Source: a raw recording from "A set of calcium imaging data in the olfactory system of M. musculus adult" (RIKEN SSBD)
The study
Two-photon GCaMP imaging in living adult mice of sensory neurons, their axon terminals in glomeruli, and mitral/tufted cells. The collection compares activity during nasal airflow (natural breathing, artificial sniffing or continuous flow) and during odors at several dilutions.

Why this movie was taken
It is one odor recording of many, octylamine 1:100 (dilution inferred from the file name), in a tracheotomized mouse with artificial sniffing, one cycle per 0.6 s (inferred). GCaMP3 labels mitral/tufted cells, here probably their dendrites in glomeruli (inferred). Both panels show the same 509 x 509 µm field. Left: fluorescence in gray, fixed contrast, lightly smoothed. Right: dF/F against the mean of 48-53 s, blurred by 4 µm: black no change, red +30%, yellow +80%, white +150% or more, blue -25%, cyan -50%. Frames are 0.429 s apart, a 3-frame running mean, from 39.9 to 77.3 s of an 81 s recording. Stimulus times were not recorded; odor onset at about 55 s is inferred from sampled trials of the series; the offset is unknown. No motion or bleaching correction; single sniffs cannot be resolved, and fast flicker or banding may be aliasing.

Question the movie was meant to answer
Does fluorescence change around the odor presentation and, if so, where, when, in which direction and for how long?

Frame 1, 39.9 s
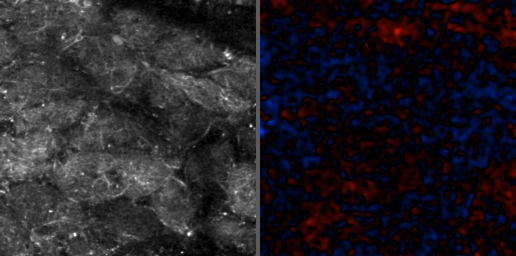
Mitral and tufted cells, the output neurons of the olfactory bulb, fill this field with GCaMP3-labelled processes, most likely their dendritic tufts in the glomerular layer. The tufts appear as rounded, finely textured domains tens of micrometres across, with brighter dendrites curving through and around them; the dark bands between are probably blood vessels or unlabelled tissue. In the bulb generally, each glomerulus collects axons from sensory neurons expressing one receptor type. Their glutamate depolarizes the tufts and raises calcium, while periglomerular and other interneurons restrain the output. Sensory neurons also respond to airflow, so artificial sniffing may rhythmically drive these cells even without odor. Octylamine will test which glomeruli are excited, which are suppressed, and for how long.

At this point, about 15 s before the inferred odor onset, the network is near its resting state. GCaMP3 signal differs only weakly from the later reference period: slightly higher in a tuft beside the large dark band and in some domains on the opposite side of the field, slightly lower in others, with no glomerulus strongly active. These patches could be spontaneous or airflow-driven calcium fluctuations, but slow tissue drift or aliased sniffing could produce them too. Tuft brightness reflects indicator expression as well as calcium, so it does not rank activity.

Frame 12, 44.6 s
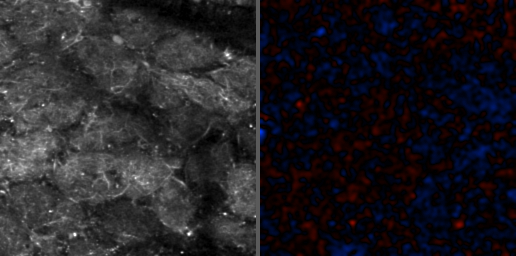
The mitral and tufted cells stay at their resting level, with only small calcium fluctuations and no sustained activation or suppression of any glomerulus. The tuft beside the large dark band, slightly elevated earlier, dips, rises again about a second later, then fades to around or just below its reference level by 44.6 s. Tufts on one flank of the field swing from slightly low to near or above reference and back to low. These reversals are as large as the differences between tufts, so none counts as a lasting response.

Such quick reversals make a steady tissue drift a less likely explanation than I first suggested, although small back-and-forth movements remain possible. Sniff-driven sensory input, undersampled here, or spontaneous synaptic activity could probably produce them too. The dendrites keep the same arrangement, so the focal plane looks broadly stable. An odor response will need to be stronger, or last longer, than this background.

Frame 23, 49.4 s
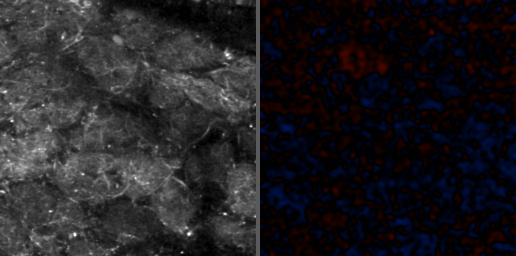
Individual glomeruli show brief, weak calcium rises at different times while the mitral/tufted population stays near rest. A tuft close to one flank rises slightly at 45.5 s. The tuft beside the large dark band follows at 46.3 s and is back near reference by 46.8 s, and its oval neighbour rises faintly at 48.5 s. By 49.4 s, a large tuft next to a small pale oval body is modestly elevated in a patchy ring, which was not evident at 48.5 s.

Because some rises roughly follow single tufts, they are probably shared activity among dendrites of one glomerulus rather than tissue movement, though aliased sniffing could shape their timing. In bulb slices, external tufted cells burst spontaneously, and sister mitral cells synchronize through gap junctions and glutamate; either could contribute. None of the earlier rises persists, and the latest cannot yet be judged. The calmer final map partly reflects entry into the reference window, so it does not show activity falling.

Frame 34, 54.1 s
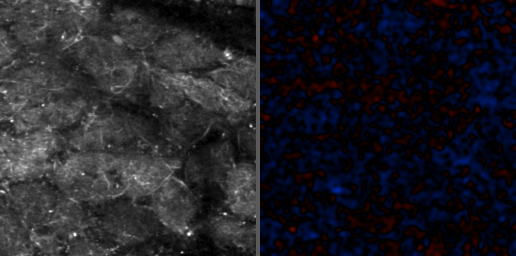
Mitral and tufted cells in neighbouring glomeruli go through another weak calcium rise, stronger and wider than most so far, and then return towards rest without odor-like activation. The fibrous tuft and its neighbour at one flank rise together by 50.2 s. The tuft beside the large dark band peaks at about 51.1 s, and both areas have lost the elevation by 51.9 s. The ring-shaped rise at 49.4 s has gone by 50.2 s, so it too was transient.

The flank tuft then falls below reference, most clearly at 53.2 s, and is recovering by 54.1 s. This could be reduced drive or interneuron inhibition after a burst, but the reference period includes the preceding rise, which exaggerates the dip. Glomeruli rising nearly together probably share airflow-driven input or local excitation, though undersampled sniffing or small movement could still contribute. Suppression during odor will need to outlast this dip.

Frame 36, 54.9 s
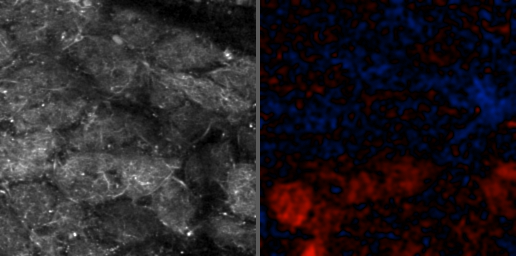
Mitral and tufted cells of several glomeruli now begin a joint calcium rise, probably the start of the octylamine response. They are still at rest at 54.5 s, but by 54.9 s a rounded tuft is up by roughly 15%, a patch at the nearby field edge by 20-30%, and the large elongated tuft and the bright tuft at one flank by 5-8%. The rounded tuft rises across its whole area, as expected if sensory axons release glutamate onto the shared dendrites of one glomerulus. Its strength and sharp boundary set it apart from the earlier fluctuations.

The other half of the field stays near reference, and the fibrous flank tuft dips again, no more than before, so suppression is unproven. The quiet half may not be unresponsive: if the scan runs across the field in that direction, those glomeruli may have been imaged just before the odor took effect. Frame averaging also weakens this first rise and may place it slightly early.

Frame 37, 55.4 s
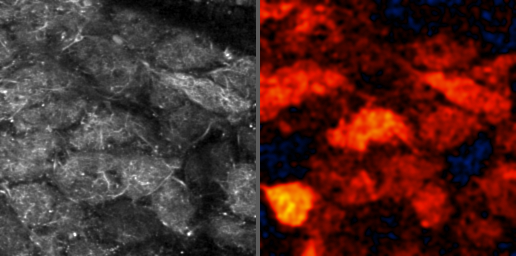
Octylamine now drives mitral and tufted cells in many glomeruli, each to a different degree. Within about 0.4 s the rounded tuft climbs from roughly +15% to +55-60%, and the central tuft goes from rest to about +40%. A broad flank tuft and the fibrous tuft opposite reach roughly +30%, the latter reversing its dip. The large elongated tuft gains about 10%, and the tuft beside the small pale oval body stays near reference.

Sharp steps between neighbouring tufts fit receptor-specific sensory input rather than movement or a global change. At this high concentration, octylamine probably binds many receptor types with different affinities, although local inhibition may also shape the strengths.

The half that was quiet at 54.9 s has largely joined in, so the earlier lag may well have come from scan timing. A moderately bright flank tuft and a dim area on the opposite side sit slightly below reference. Interneuron inhibition is possible, but these dips are no larger than the earlier background.

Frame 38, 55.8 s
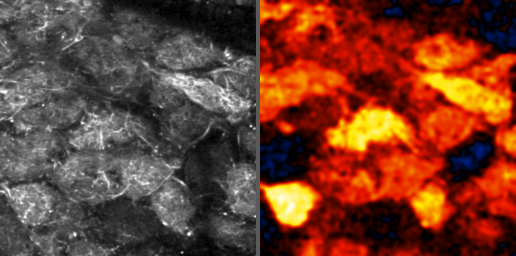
Mitral and tufted cells keep building their octylamine response, and the differences between glomeruli widen. The rounded tuft climbs to about +110%, the central tuft to about +80-90% and the fibrous flank tuft from about +30% to +70-75%; its oval neighbour reaches about +50% and a second, smaller rounded tuft next to the large elongated one about +60-70%. Continued sensory glutamate release could drive this climb; recurrent excitation among sister dendrites could help, though slice work finds it limited between tufted cells (PMC8664379). GCaMP3's slow rise and frame averaging also stretch it. A thin process leaving the central tuft rises too, probably a dendrite of one of its cells.

The tuft beside the small pale oval body has now risen weakly, so it is not silent. The moderately bright flank tuft and the dim area opposite stay about 2% and 5% below reference while their neighbours brighten. The first dip lies within that tuft's pre-odor swings and the second only at their edge, so active inhibition is possible but unproven.

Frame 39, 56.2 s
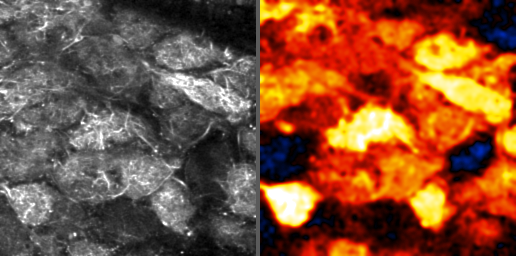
Mitral and tufted cells in the strongest glomeruli are still gaining calcium, about 1.3 s after the first rise, while others begin to level off. The central tuft passes from about +80-90% to +115-125%, with the process leaving it brightening along its length, and the fibrous flank tuft reaches about +105%. Their oval neighbour nearly doubles, to about +90%, so it was activated later or more slowly. The broad flank tuft barely gains, perhaps because weaker sensory input is already balanced by inhibition. The rounded tuft reaches about +135-140%, with its brightest parts at the display ceiling.

A small rounded patch next to the large weakly active tuft rises only to about +10% while its surroundings gain more, as expected of a separate glomerulus with weaker or delayed drive, or stronger inhibition.

The two areas below reference stay there, now for about 0.8 s: the dim area by about 7%, just beyond its pre-odor swings, and the flank tuft by about 3%, still within them. Early inhibition is therefore plausible in the first and unproven in the second.

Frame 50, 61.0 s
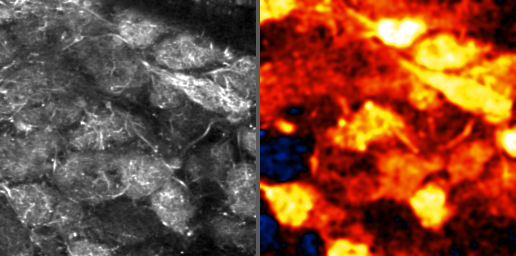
The octylamine response now changes from a shared rise into separate time courses, with some glomeruli adapting while others are recruited late. The central tuft falls from about +115-125% to +65-70%, and the rounded tuft declines steadily after about 57 s to +85-90%, while the second rounded tuft next to the large elongated one holds near +90-100%. The oval tuft peaks around 57-58 s, whereas its small neighbour along the dark band climbs from about +50% to near the ceiling by 59 s and stays there. Receptor affinity, sensory adaptation and growing inhibition could all contribute; glutamate imaging shows that sensory drive itself can adapt or facilitate differently between glomeruli (PMC8059884).

The dim area is evidently a glomerulus: about 5% below reference until 58.0 s, it crosses zero by 58.8 s and reaches about +40-50%, its texture emerging as it brightens. The small patch that had barely responded is recruited late too, to about +40%. Slowly building excitation explains both; early inhibition is possible for the dim one. The moderately bright flank tuft stays 2-5% below reference for the whole 5 s, longer than any earlier dip but no deeper, so suppression is suggested rather than established.

The large elongated tuft is probably two glomeruli, since one half fades towards rest while the other holds near +45-50%.

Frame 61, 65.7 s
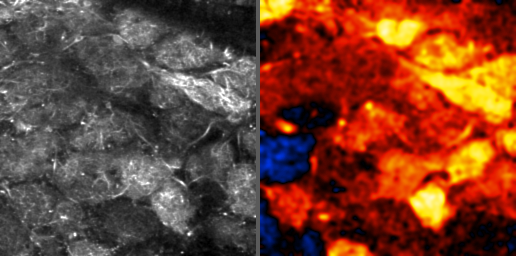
The mitral/tufted response keeps redistributing instead of ending: some glomeruli adapt, others still gain calcium. The central tuft falls from about +65-70% to +35-40%, and the rounded tuft bordering the suppressed one drops from about +90% to +30%. These declines take seconds, longer than GCaMP3's decay alone would need, so drive is probably waning through sensory adaptation or growing inhibition. The late-recruited dim glomerulus meanwhile climbs from +45% to about +75-80%, and the fibrous flank tuft and the second rounded tuft, next to the large elongated one, hold. Such opposite changes argue against bleaching or a simple odor offset.

The suppressed flank tuft deepens to about -10% by 63 s, up to -18% in places, then plateaus while its active neighbour keeps fading. This is now well beyond its pre-odor swings, and less stray light from that neighbour cannot explain the whole dip. Stronger interneuron inhibition could, but so could loss of airflow-driven excitation: in other recordings, mitral/tufted suppression usually came with less glutamate input (PMC8059884). Two small domains near the same flank also stay below reference, so suppression is not confined to one glomerulus.

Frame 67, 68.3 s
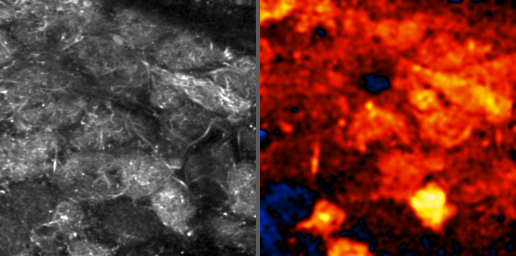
Octylamine has probably just been removed: glomeruli that had held distinct response levels for seconds now switch almost together from about 67.0 s. The fibrous flank tuft falls from about +85% to +50%, the small tuft along the dark band to about +40%, and the late-recruited glomerulus to about +20%, as expected if sensory glutamate release stops and GCaMP3 signal decays. The second rounded tuft, next to the large elongated one, barely falls, so its calcium outlasts this change.

The suppressed flank tuft climbs from about -10% to +5-10% by 68.3 s, probably as inhibition lifts or its airflow-driven input returns. The rounded tuft just below it does the reverse, dropping from about +30% to -5%, which suggests lingering inhibition, after-hyperpolarization or reduced sensory drive once excitation ends. Beside it, a small tuft active mainly at one bright spot rises to about +45% together with the thin process leaving it, and another thin process nearby brightens too: an apparent off-response, perhaps from disinhibition. Because the sniff rhythm is imposed, a burst of sniffing is an unlikely cause. These opposite changes follow tuft boundaries while the dendrites stay in place, so movement is an unlikely cause too.

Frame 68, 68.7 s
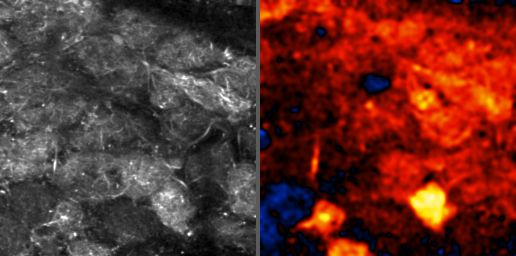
Mitral and tufted cells continue to relax unevenly after the probable end of octylamine. The central tuft falls within 0.4 s from about +35% to +15-20%, keeping only a small hotspot at its edge, and the broad weak elevation beside it sinks towards rest. This is fast enough to suggest that sensory drive has stopped, with GCaMP3 decay setting much of the pace and inhibition possibly helping.

The second rounded tuft, next to the large elongated one, and the small off-responding tuft hold their levels, while the fibrous flank tuft loses about a fifth of its signal. A uniform change in brightness would not spare the first two, so these glomeruli probably retain slower synaptic drive or residual calcium.

The first rounded tuft, which fell below reference after odor, stays near -5%, slightly beyond its pre-odor swings; lingering inhibition, after-hyperpolarization or reduced drive remain possible. The previously suppressed flank tuft is about 5% above reference and falling, with no sustained rebound.

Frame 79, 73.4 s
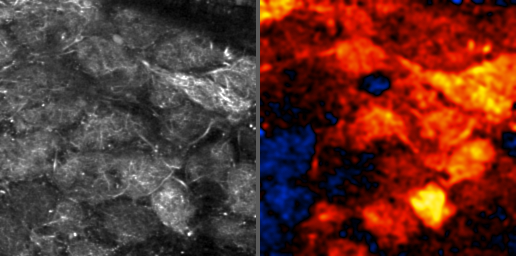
Mitral and tufted cells enter a slow second phase of activity instead of simply relaxing. From about 69.6 s the late-recruited glomerulus climbs again from roughly +20% to +50-60%, and the fibrous flank tuft regains about +50-55%. The central tuft follows more gradually, from +15-20% to about +30-35%, its outgoing process brightening with it, and the tuft beside the small pale oval body passes its first peak at about +40%. A dim tuft near the small off-responding one also rises to about +30%, while the off-responder fades to about +20%. The second rounded tuft slips only slowly, to about +75%, and the small tuft along the dark band drops to near +15%.

Meanwhile the previously suppressed flank tuft sinks again, to about -5% by 71.7 s and -8% by 73.4 s, so its release was only temporary. The first rounded tuft below it remains suppressed.

Leftover calcium cannot explain a rise; renewed drive is needed. Because several odor-driven glomeruli return while the same tuft is suppressed, residual octylamine is possible, as are rebound and disinhibition. The thin process that brightened at the switch fades with the off-responder, as a calcium off-response would. Small inert bright bodies keep their sharpness and place, so a focal shift is an unlikely cause.

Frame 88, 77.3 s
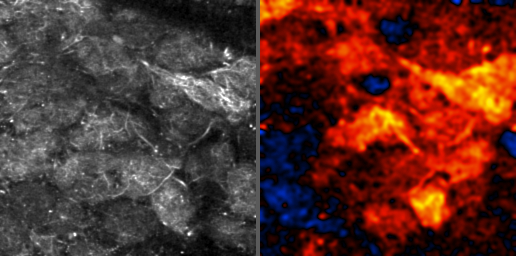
Mitral and tufted cells remain far from rest about 10 s after the probable odor offset, and their glomeruli continue to diverge. The central tuft gains further, from about +30-35% to +45% by 76.0 s, then plateaus. The second rounded tuft, next to the large elongated one, slips from about +75% to +50-60% and the late-recruited glomerulus from +50-60% to about +40%, while the fibrous flank tuft holds. Residual octylamine or slow network excitation could sustain them, but different balances of drive and inhibition are needed.

Suppression also moves: the small tuft along the dark band, among the most strongly driven during odor, slides from about +10% at 73.4 s to about -5% by 76.0 s and stays there, and a tuft at the far edge that was also saturated ends near -10%. With the first rounded tuft, that makes three strongly excited glomeruli that end low, perhaps through inhibition, after-hyperpolarization or depressed sensory drive. The two suppressed flank tufts remain low, the upper weakening slightly. The off-responder shrinks back to its single bright spot, so its response was transient, and the thin process that brightened with it fades as well.

Dendrites in the central tuft stand out more as it brightens. Small inert bright bodies stay sharp and in place, so this is probably calcium rather than a change of focus.

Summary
Mitral and tufted cells sum receptor-specific sensory input with local inhibition, so glomeruli responded separately. Before odor (39.9-54.5 s) calcium only fluctuated weakly. From about 54.9 s many tufts rose within 1-2 s, the strongest beyond +120%. From 57 to 66 s some tufts adapted and others rose late, while a flank tuft, at first only 2-5% below reference, fell to about -10%. Near-simultaneous changes between 67.0 and 68.7 s suggest odor offset, with a small tuft giving an off-response. A slower second phase followed from 69.6 s, and activity and suppression persisted at 77.3 s.

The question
Fluorescence changes clearly around the inferred onset. Most glomeruli increase from 54.9 s, broadly by 55.4 s, with sharp differences at 56.2 s. The flank tuft decreases clearly only from about 62 s to 67 s, briefly rises above reference by 68.3 s, then falls again. Many changes last at least 22 s, to 77.3 s, where the movie ends before recovery. The movie therefore answers where and in which direction well, but timing and duration only partly: stimulus times are unknown and offset is inferred. Two repeat octylamine trials of the same field show the same onset to within a frame or so, a switch at 67 s, the off-response and the second phase, so these are not chance fluctuations. The flank tuft's late dip recurs clearly in one repeat and weakly in the other; its slight early dip recurs in neither. Small inert bright bodies stay sharp and the field shifts by less than 1 µm, so movement or a focal shift is an unlikely main cause. Without a blank trial, octylamine is the probable cause, not a proven one.

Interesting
1. A dim glomerulus hovers about 5% below reference until 58.0 s, then reaches about +75-80% by 65.7 s. The late recruitment is convincing and recurs in both repeats, though it starts about 1-2 s earlier there; the early dip does not recur. Slowly building sensory drive, or inhibition overtaken by excitation, could explain it. Glutamate imaging, a concentration series and GABA receptor block would test this.

2. The rounded tuft that reaches about +135% at 56.2 s lies about 5-8% below reference from 68.3 to 77.3 s, and 7-13% below in the repeats. Strong excitation may recruit lasting inhibition or after-hyperpolarization, or sensory drive may stay depressed; elsewhere, suppressed mitral/tufted calcium usually came with reduced glutamate input (PMC8059884). I am fairly sure of the sign change, since it recurs and persists, but not of the cause. Voltage recordings and glutamate imaging, with and without GABA block, could separate these.

3. Several tufts regain calcium after 69.6 s, including the fibrous, late-recruited and central ones, in all three trials. Residual odor, rebound or network excitation could drive this. I am fairly sure of the rise but not of its source. A photoionization detector and sensory-axon imaging would help.

